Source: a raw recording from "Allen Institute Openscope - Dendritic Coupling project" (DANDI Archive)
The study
Awake, head-fixed mice free to run on a wheel watch Gabor-patch sequences or natural movies whose learned patterns are sometimes violated. A dual-beam two-photon mesoscope images two depths of visual cortex at once, to ask whether coupling between apical dendrites and cell bodies depends on how well visual input matches predictions.

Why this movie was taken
It is one recording of many, not chosen for what it shows, and may be uneventful. Male mouse 631188 (Rbp4-Cre;Camk2a-tTA;Ai93, 152 days old), primary visual cortex; GCaMP6f in layer 5 pyramidal neurons brightens as calcium rises with activity. Left panel: nominal 20 µm, aimed at apical dendrites. Right: nominal 300 µm, aimed at cell bodies. Bright cells can ghost at the same spot in the other panel. Clip 0 to 50.12 s, 160 frames, each averaging 3 raw frames (9.5 Hz), so fast events are blurred. Motion-corrected and denoised by the authors; fixed contrast set separately per panel, gamma 0.7; scale not recorded; may be rotated or mirrored. Movies: 'flower' reversed then forward 0.8-9.8 s; 'worms' forward then reversed 10.8-19.8 s; 'Touch of Evil' forward then reversed 20.8-29.8 s; 'flower' forward 30.8-39.8 s; 'flower' reversed then forward 40.8-49.8 s; blank screen between. Recorded running speed is 0 throughout.

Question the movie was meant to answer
Does activity in the dendrite and cell-body planes change over time, where, and does it relate to the movies or their reversals, or between planes?

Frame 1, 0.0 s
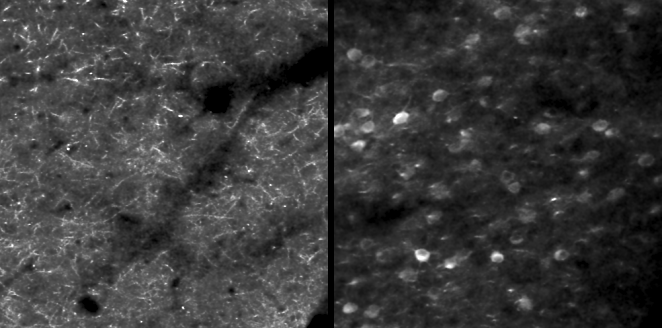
Layer 5 pyramidal neurons in mouse visual cortex span most of the cortical depth. The cell body sits deep, collects input on its basal dendrites and sends output, while one apical trunk climbs to layer 1 and branches into a tuft that receives largely feedback and long-range input. In other work, back-propagating spikes and local NMDA or calcium spikes raise calcium in these tufts, and their coupling to the soma varies. The experiment asks whether natural movies, run forward or reversed, change that coupling, with GCaMP6f reporting calcium at both levels.

The mouse is still and the first movie has not begun, so this is a baseline. In the superficial plane, thin, short branch segments form a dense mesh, as expected where tuft branches cross a thin optical section; the dark band and round gaps are probably blood vessels or their shadows. In the deep plane, scattered somata mostly show dim rings, because GCaMP stays largely out of the nucleus. A few are much brighter, including one with a thin process leaving its body. These may be firing, or may simply hold more indicator or resting calcium; one frame cannot tell. Nor does it show which tuft branch belongs to which soma.

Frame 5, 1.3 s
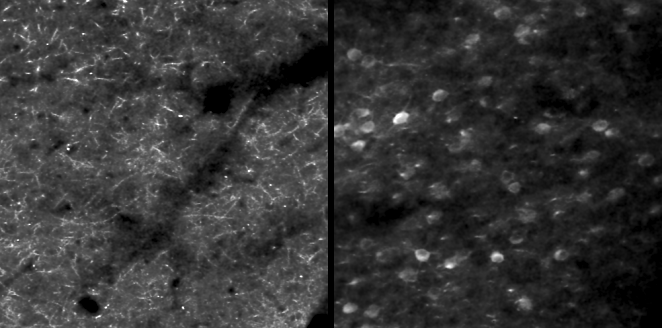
A few layer 5 neurons are coming down from activity that began before the clip, while most of the population holds steady. In the deep plane, one of the brightest somata in the lower part of the field dims until its nucleus shows as a darker centre, and a soma near the top edge also fades. A short bright segment, probably a dendrite or axon piece crossing the plane, loses most of its signal by 0.6 s. This time course fits calcium being pumped out and GCaMP6f releasing it after spiking stops.

That partly answers the earlier question: these cells' brightness did include recent activity. The brightest soma farther up stays bright, so it may still be firing or simply hold more indicator.

The fading starts before the reversed flower movie begins at 0.8 s, so the movie did not trigger it. About half a second after onset, the deep plane shows no population response, but in the tuft plane a few branch pieces beside a small round vessel near the bottom begin to brighten together at 1.3 s. An early scene could drive them, or they could be spontaneous; one showing cannot tell.

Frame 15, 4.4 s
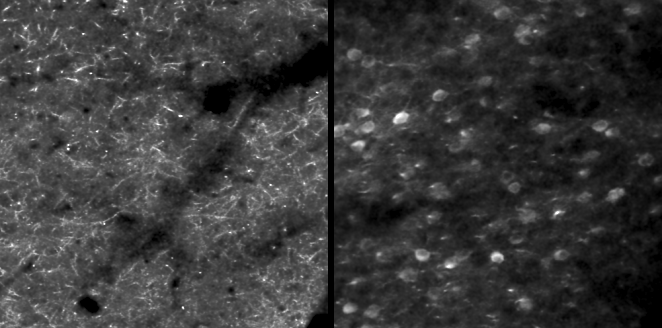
During the first three seconds of the reversed flower movie, most layer 5 somata stay near baseline while a few tuft branches respond first. The branch pieces beside the small round vessel peak at 1.6 s and fade over the next second or so, as expected for one brief calcium entry. Their rise within a second of onset could reflect an early scene or spontaneous input. In the deep plane, a top soma lifts briefly at 2.8 s.

Between 3.8 and 4.4 s, two left-side cells lift, then a soma toward the right side and a short process nearer the centre brighten within about half a second. Such abrupt rises fit calcium entering during spike bursts, driven by a scene or by spontaneous firing.

Over the same interval a diffuse signal rises across both planes at once. In other work, neuropil signal is coherent over hundreds of micrometres independent of the stimulus (PMC5519560), so shared neuropil activity is plausible, but a shared optical change would look the same. It should not be read as coupling of particular tufts to somata.

The persistently bright upper soma barely changes, which favours high indicator or resting calcium over bursts.

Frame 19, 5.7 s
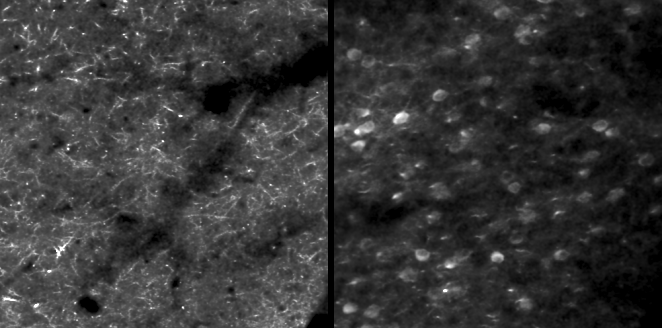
Activity passes through a few layer 5 cells, then a small group of tuft branches lights up. At 4.7 s, scattered tuft pieces brighten as the short central process in the deep plane peaks. The right-side soma fades. By 5.0 s, one of a touching pair on the left and a compact cell or process below it have brightened sharply; a top-edge soma and another upper-left cell join, so this is a loose group. The first two are dimmer by 5.7 s, fitting short spike bursts followed by calcium clearance.

In the tuft plane, connected branches in the lower left begin to brighten at 5.4 s and peak at 5.7 s, together with elongated pieces nearby, while most of the mesh stays unchanged. A small bright process low in the deep plane rises and peaks over the same moments, with a faint body beside it, so it is a candidate partner; one shared event proves no link. In sparsely labelled V1 neurons, nearly all tuft events spread through the tuft and also appear in the soma (PMC6974354), which favours a whole-cell event over an isolated branch spike, though this frame cannot decide.

If the movie halves are equal, the reversed-to-forward switch falls near 5.3 s. Several deep rises precede it.

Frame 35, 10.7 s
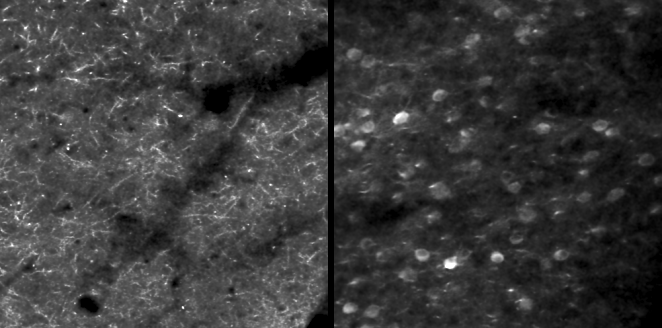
Soon after the likely reversed-to-forward switch, several layer 5 neurons fire in turn and small sets of tuft branches join them. A cell of the left cluster flares at 6.0 to 6.3 s and a left-edge soma at 6.3 s, while a top-edge soma that first rose at 5.0 s peaks again. At 6.9 to 7.3 s a different soma, above and to the right of the persistently bright cell, flares; a curved process and its blurry body peak beside the left cluster, fitting spikes invading a neurite of the same cell. Most have largely faded by 8.2 s. A lower soma then bursts at 9.8 s and again at 10.7 s, so its firing is repeated and lasts into the blank.

The lower-left tuft branches have largely cleared by 6.6 s. A few separated spots brighten together at 6.0 s, and the branch pieces beside the small round vessel, active at 1.6 s, light up again at 7.6 s. A compact tuft spot well to the side of the lower soma lifts with each of its bursts, hinting at a shared cell.

The activity follows the likely switch near 5.3 s, but the top-edge soma began earlier and one presentation cannot separate a reversal response from scene tuning.

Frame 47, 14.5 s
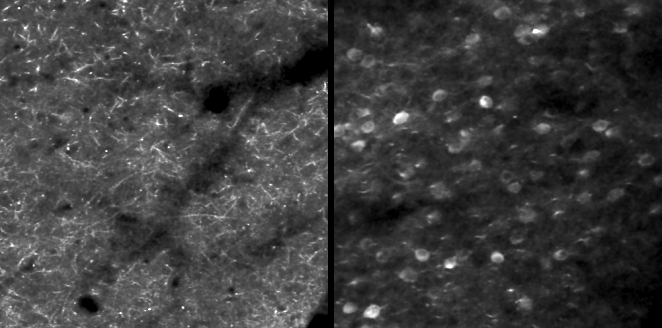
Around the start of the forward worms movie a small tuft event occurs, layer 5 then rests, and several cells fire almost together. At 11.0 s, branch pieces at the left and lower left of the tuft plane flare and fade within about half a second, while a compact deep cell left of centre and the already active lower soma peak. They begin to rise in the time bin that contains onset at 10.8 s, too close to call a movie response. The lower soma fires again at 12.6 s, then fades by about 14 s, with its tuft spot falling too; repeated bursts rather than slow clearance explain its long signal.

A bottom-left soma flares at 14.2 s, and a single curved branch in the lower-left tuft plane peaks with it. Two cells near the top and one right of the persistently bright soma follow by 14.5 s. Pieces at the right edge of the tuft plane also light up at 14.5 s. This is the most synchronous activity so far, but it is staggered over several tenths of a second. Because the cells are scattered, shared input from a scene or internal state is plausible, and chance overlap remains possible. It precedes the likely reversal near 15.3 s.

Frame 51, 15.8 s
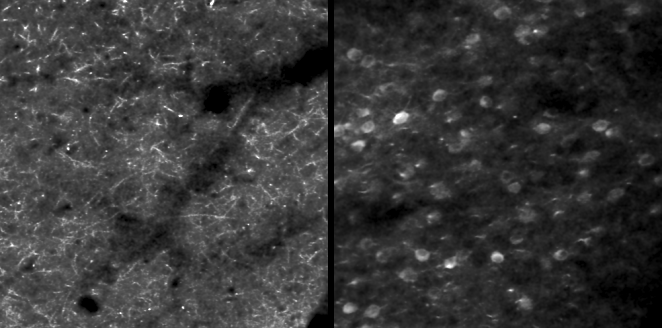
The synchronous layer 5 burst dies away while a tuft event and a second set of deep cells peak together. In the deep plane, the bottom-left soma loses most of its signal by 14.8 s. The soma right of the persistently bright cell stays bright until 14.8 s, then fades to a dim ring by 15.8 s, so its firing probably lasted longer.

In the tuft plane, a long oblique branch below the large vessel and three compact spots nearer the vessel's shadow rise by 14.8 s, peak at 15.1 s and fade together. Their shared timing suggests one neuron's tuft, with the spots being branches crossing the plane steeply. The right-edge pieces lit at 14.5 s peaked earlier, so they may be a separate event.

Also at 15.1 s, an upper-left cell with a nearby process, a left-edge soma and a lower-right process flare. This coincidence permits back-propagation or shared input, but proves neither. All these rises precede the likely reversal; only a top-edge tuft segment, bright from 15.4 s, follows it closely.

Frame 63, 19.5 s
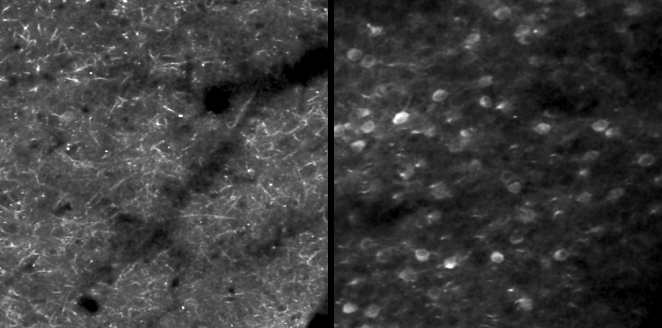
Layer 5 falls nearly silent early in the reversed half of worms, then one neuron fires strongly alone before a few others join. The lower soma that fired around 9.8 to 12.6 s bursts again, rising at 17.3 s and peaking at 17.7 s, filling its outline. About half its rise remains at 18.3 s and a third at 18.6 s. By 19.2 to 19.5 s, an upper-left cell, a faint body beside the persistently bright soma and a compact process farther right brighten, suggesting brief shared input or chance overlap.

If the movie reverses at 15.3 s, scenes shown during the 13.9 to 14.5 s burst should return around 16 to 17 s, yet no comparable burst appears then. This weakens simple scene tuning, although motion-direction preference or trial-to-trial variability could also explain it.

The tuft spot well to the side of the lower soma peaks with it at 17.7 s, as it did in the earlier bursts. A second spot almost directly above the soma does the same, but there a ghost cannot be excluded. The sideways spot is the best sign so far of a tuft branch following one soma over separate bursts, although no trunk is seen. A few top-edge and upper-left tuft pieces also lift at 19.2 s.

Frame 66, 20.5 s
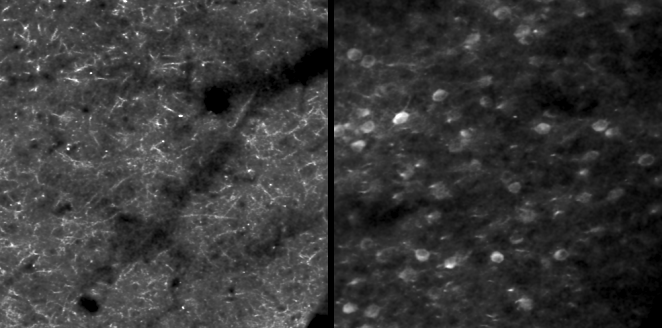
Layer 5 returns toward baseline as worms ends, apart from one brief solo event. The faint body beside the persistently bright soma and the compact process farther right lose most of their signal by 19.9 s; the upper-left cell keeps about half of its rise then and is near baseline by 20.5 s. This fits short spike bursts followed by calcium clearance, not sustained firing.

At 19.9 s, a soma near the right edge flares as a ring with short processes lit around it, dims by 20.2 s and is near baseline at 20.5 s. Calcium probably rose through its cytoplasm and the bases of its dendrites during a short burst, while the nucleus, holding little GCaMP, stayed dark. The timing straddles the movie's end at 19.8 s, so a late scene, the switch to blank or spontaneous firing could each explain it. One cell is not a population offset response.

The tuft mesh stays unchanged apart from a few faint isolated spots at 19.9 s, so this burst has no clear partner there.

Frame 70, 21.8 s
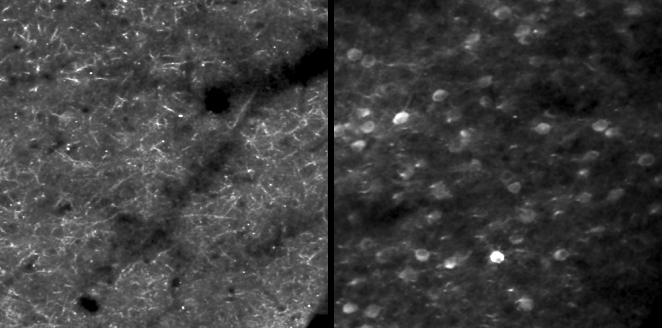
Layer 5 stays near baseline through the start of Touch of Evil, then a single neuron fires hard. One of the steadily bright ring-shaped somata low in the field, a neighbour of the cell that flared at 17.7 s, rises only slightly through 21.4 s and then jumps within about a third of a second, nearly filling its outline, with short processes now visible around the body. This abrupt rise fits a strong spike burst that raises calcium through the cytoplasm and probably into the proximal dendrites; a small darker patch remains, likely part of the nucleus.

The movie began at 20.8 s, so this burst comes roughly 0.6 to 1 s after onset, late for a simple onset response. Its near neighbours do not join in, and only a left-cluster cell lifts weakly, so no population onset response appears for this third movie either.

In the tuft plane, the separated spots that lit together at 6.0 s brighten again at 21.1 s, before the burst. Their joint return suggests one cell or shared input, and their activity in two different movies argues against tuning to a single scene. No tuft piece clearly follows the bursting soma, though its tuft may lie outside the imaged plane.

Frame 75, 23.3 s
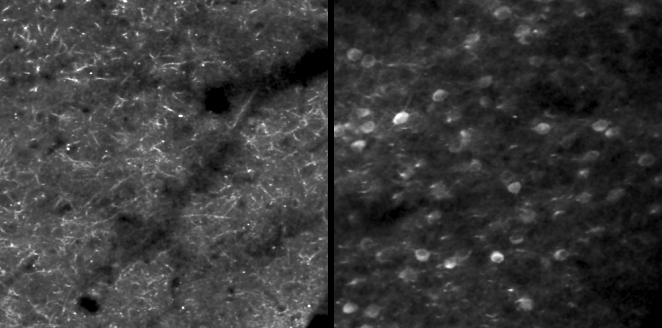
The bright ring-shaped layer 5 soma is clearing calcium after its strong burst and nearing its own high resting level. It is still intense at 22.1 s, then dims in steps; about half of the rise is gone by 22.4 to 22.7 s and some four fifths by 23.3 s, when a darker, probably nuclear, patch stands out inside a rim that is still bright. That rim was bright before the burst too, so most of what remains is resting signal, from extra indicator or raised resting calcium. The smooth fall needs no continued firing, although a few late spikes could have slowed it.

Farther up and slightly to the right, another soma lifts modestly at 23.0 to 23.3 s, just as the first is fading. This fits a small spike burst, and the staggered timing gives no sign of shared drive. Most other cells hold steady, so forward Touch of Evil has not recruited the population some 2.5 s in.

A few short tuft pieces brighten briefly at 22.7 s while most of the mesh is steady. They have no clear counterpart among the deep somata.

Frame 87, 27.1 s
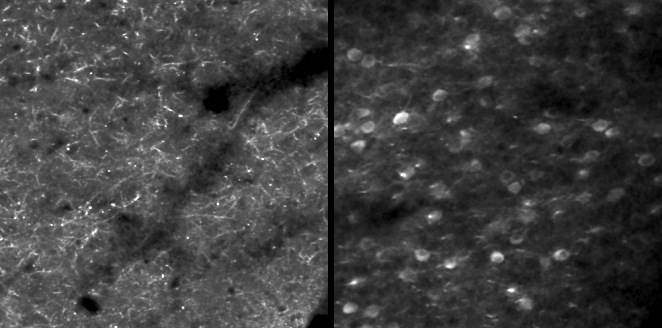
Layer 5 stays quiet through the end of forward Touch of Evil, then a tuft event and several deep cells become active together. The upper soma that lifted at 23.3 s fades by 24.6 s. The bright ring-shaped soma settles by about 24 s at roughly its level before the burst, which marks that level as rest.

A bottom-left cell flickers at 25.8 s and a left-of-centre cell peaks at 26.5 s, followed by a process low in the field at 26.8 to 27.1 s and by a top soma and others at 27.1 s.

In the tuft plane, the separated spots active at 6.0 and 21.1 s lift weakly near 25.5 s. Clustered beads and branch pieces in the lower left then light up between 26.8 and 27.1 s, from calcium entering several branches, probably of one tuft. A deep soma near the matching position brightens then too, making it a candidate parent, but several other deep cells do so at the same moment and no trunk is visible. The beads have no bright counterparts at matching deep positions, so they are not ghosts.

The main recruitment follows the likely reversal near 25.3 s by more than a second, late for a sharp switch response; reversed scenes or spontaneous shared drive could explain it.

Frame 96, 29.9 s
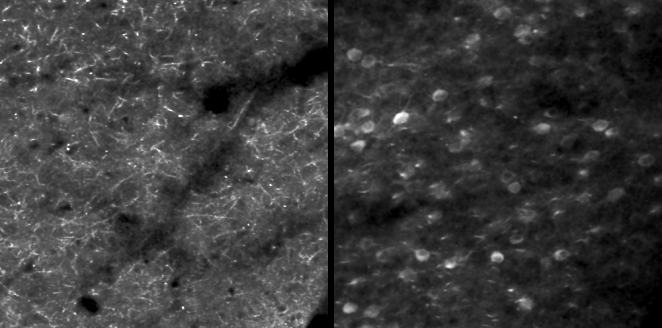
The shared layer 5 activity ends quickly, leaving one slower-clearing process and then two separate solo bursts as reversed Touch of Evil finishes. The beaded tuft branches still peak at 27.4 s, are down to well under half by 27.7 s and are back in the mesh by 28.1 s. The candidate parent soma and the top soma fall from their 27.1 s peaks slightly sooner. This fits brief calcium entry followed by clearance. The overlap keeps a tuft-soma pairing possible, but many cells declined together and no trunk is seen, so shared input remains an alternative.

A compact process low in the deep plane dims more slowly, reaching baseline around 29 s, with a small second lift at 27.7 s, so it probably received further spikes. The bright ring-shaped soma stays nearly unchanged, as expected for a high resting signal.

A top-edge soma flares at 28.7 s and fades within about a second. A soma near the bottom brightens at 29.6 s and is already dimmer by 29.9 s. Both began before the movie ended at 29.8 s, so they are not offset responses, and neither has a clear partner in the tuft mesh.

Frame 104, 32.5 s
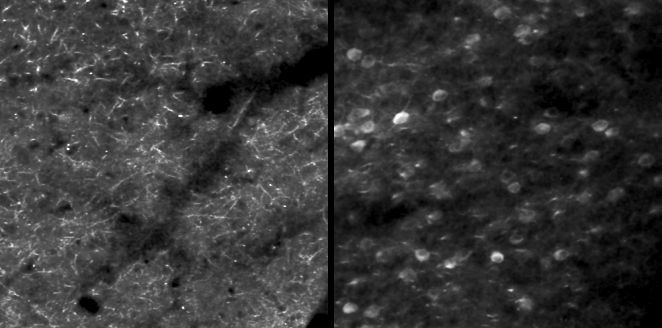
Two neighbouring layer 5 neurons respond in quick succession shortly after forward flower begins, while most of the population stays at baseline. The bottom soma from the last note first finishes dimming, and the blank passes quietly. After the 30.8 s onset, an oval soma in the left-edge cluster brightens clearly by 31.2 s. A soma above it then flares between 31.2 and 31.5 s, filling its outline. The oval cell has dimmed by 32.2 s and the upper one is nearly back to its earlier level, as expected for short spike bursts followed by calcium clearance.

The oval cell's rise, within about 0.4 s of onset, is the closest so far to an onset response. The upper cell's later rise could reflect an early scene, and spontaneous firing could explain either. Only a repeat of this movie could separate these.

The tuft mesh stays unchanged, so neither burst has a visible partner there.

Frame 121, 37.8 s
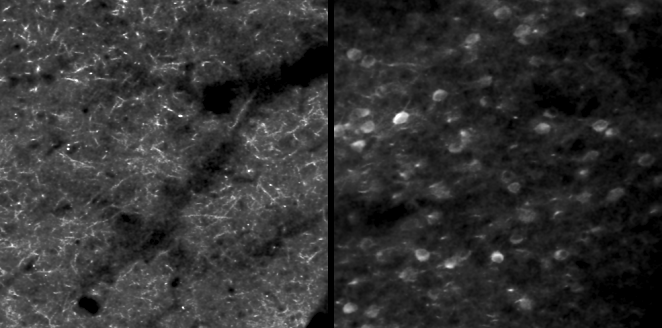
Layer 5 neurons fire one after another in small groups through forward flower, with no sustained population response. The bright ring-shaped lower soma bursts at 32.8 s. At 33.1 s the upper-left soma active at 31.5 s fires again and a curved soma right of the persistently bright cell flares. At 33.4 s two aligned short processes brighten, probably dendrites of one cell, and fade by 34.4 s, when the lower soma bursts again. A bottom-left cell follows at 35.0 s, one of a central pair and a neighbour at 35.3 s, and a compact body farther up and a top-edge soma at 35.9 s. A left-cluster cell and the right-side soma peak at 36.6 s, then a ring-shaped soma beside the dark vessel region at 36.9 s. All are near baseline by 37.8 s, consistent with brief bursts and calcium clearance.

In the tuft plane, pieces at the right edge and below the large vessel brighten at 36.9 s, some peaking with the ring-shaped soma; one oblique branch peaks at 37.2 s. No trunk links them.

This movie contains no listed reversal, so mid-movie clusters like this need no reversal. That weakens a reversal-specific reading of the earlier ones.

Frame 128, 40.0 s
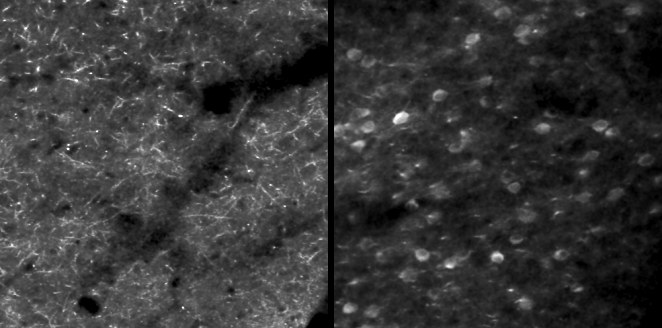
Layer 5 stays near baseline for the first part of this interval, then two widely separated structures become active together as forward flower nears its end. A top-edge soma lifts slightly at 38.8 s. Between 38.5 and 39.1 s, a branched structure beside the dark, probably vascular, region left of centre and a compact cell or process in the lower right brighten from near background. Both peak at 39.4 s and have lost more than half of their signal by 40.0 s, as expected for short spike bursts followed by calcium clearance. The forked shape suggests calcium spread into dendrites near a branch point or a small, partly sectioned soma.

Their shared timing permits common input, but two structures could also coincide by chance. Both rise before the movie ends at 39.8 s, so this is not an offset response, though a late scene could drive it. A top soma looks modestly brighter by 40.0 s, too weakly to count as a population response to the blank.

A few small tuft spots brighten with them at about 39.4 s while the rest of the mesh stays unchanged. Such spots have lit at other times without these deep cells, so they are weak evidence for a link.

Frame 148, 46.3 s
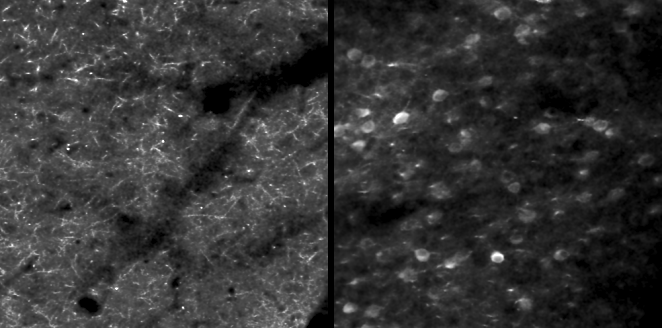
The second showing of reversed-then-forward flower brings back several events from the first, the clearest sign yet of movie-related activity. In the tuft plane, the branch pieces beside the small round vessel flare at 41.6 s, 0.8 s into the movie, exactly where they peaked the first time, with little activity between showings except their flare at 7.6 s.

In the deep plane, a lower soma lifts at 41.3 s, a left-cluster soma and a right-side process at 42.6 s, and that process again at 43.8 s. The same left-cluster soma then flares strongly at 45.7 s, about half a second earlier in the movie than before. By 46.3 s the top-edge soma brightens again, thin processes light up at the upper left and on the right, and the bright lower soma bursts. The separated tuft spots seen at 6.0 s also return at 46.3 s.

Most of these follow the likely switch near 45.3 s, as in the first showing, so scene tuning or a response to the switch is plausible. In other work, mouse V1 cells answer repeated natural movies with sparse, well-timed episodes (PMC8397750).

The match is partial: the right-side soma active at 4.4 s and the lower-left tuft event do not return. Two showings cannot exclude coincidence.

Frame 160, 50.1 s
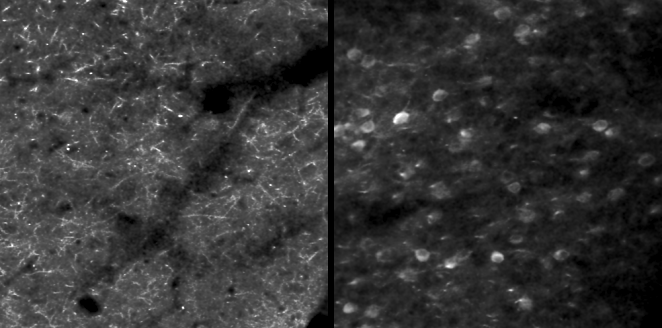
Layer 5 quiets after the cluster near the likely switch to forward play, then two neurons fire separately and a repeating tuft event returns. The processes lit at 46.3 s have fallen close to background by 47.0 s, and the top-edge soma fades too. The bright lower soma settles back from its 46.3 s burst.

At 47.9 s the tuft branches beside the small round vessel flare once more, 7.1 s into the movie; in the first showing they flared 6.8 s in. With the matched pair at 0.8 s, they have now lit twice in each showing of this movie and brightly in no other, which fits tuning to its scenes. A soma near the top of the deep plane flares at the same moment, but it stayed dark during the other three tuft flares, so it is unlikely to be the parent.

A compact soma right of the persistently bright cell flares between 48.9 and 49.5 s and loses most of that signal by 50.1 s, fitting a short burst. It began before the movie ended, so it is not an offset response, and it has no match in the first showing.

Most other activity remains sparse, staggered and hard to link across planes.

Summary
Layer 5 pyramidal neurons combine basal input near the soma with feedback and long-range input to an apical tuft in layer 1. Spikes or local dendritic events admit calcium, which GCaMP6f reports. In this still mouse, activity was sparse and staggered: individual somata brightened abruptly, usually fading within about a second, while most of the population held steady.

One lower soma burst repeatedly between 9.8 and 12.6 s and again at 17.7 s. A neighbouring ring-shaped soma, bright throughout, burst at 21.8, 32.8, 34.4 and 46.3 s and returned each time to a high resting level. Looser groups became active at 5.0 to 7.3, 14.2 to 15.1, 26.5 to 27.1, 35.0 to 36.9 and 45.7 to 46.3 s.

Tuft events were brief and confined to small sets of branches, at 1.6, 4.7, 5.7, 7.6, 11.0, 14.2 to 15.1, 27.1, 36.9, 41.6 and 47.9 s. A diffuse signal also rose and fell together in both planes. By the end, both planes closely resembled their starting state.

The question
Partly. Activity clearly changes over time, in scattered somata and processes in the deep plane and in small sets of branches in the tuft plane.

No onset, offset or reversal recruited the whole population, but the repeated movie gives a partial match. One set of tuft branches lit 0.8 s and about 7 s into both showings of reversed-then-forward flower, and brightly at no other time. A left-cluster soma, a top-edge soma and a second set of tuft spots each had a burst about 5 to 5.5 s into both showings, shortly after the likely reversal. Scene tuning or a switch response could explain this; other structures did not repeat, and some of these also fired elsewhere. The cluster at 14.2 to 15.1 s preceded a likely reversal, and that at 35.0 to 36.9 s came without one.

Between planes, the best pair is the lower soma and a tuft spot well to its side: they rose together in bursts around 9.8 to 12.6 s and at 17.7 s. Single-event pairs occurred at 5.7, 11.0 and 14.2 s. No trunk links any pair. Somata that fired without a tuft partner do not show decoupling, because their tufts may lie outside the plane. The shared diffuse signal could be neuropil activity or a common optical change, so it is not evidence for soma-tuft coupling.

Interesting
First, one set of tuft branches marks the same two moments in both showings of one movie. Scene-tuned input to one cell is a good guess; my confidence in the timing is high and in the cause moderate. Many repeats with eye tracking would test it.

Second, neighbouring tuft branches brighten together while surrounding ones stay quiet. In sparsely labelled V1 layer 5 cells, tuft events are mostly tuft-wide and shared with the soma (PMC6974354), so whole-cell events are more likely than local spikes. Sparse labelling with traced trunks and simultaneous soma imaging would decide.

Third, a few somata stay bright throughout, and the brightest looks nearly filled. They may hold excess indicator, have raised resting calcium or fire steadily. The persistence is clear; the cause is not. Nucleus-to-cytoplasm ratios, a calcium-insensitive reference marker and targeted electrical recording could separate these.

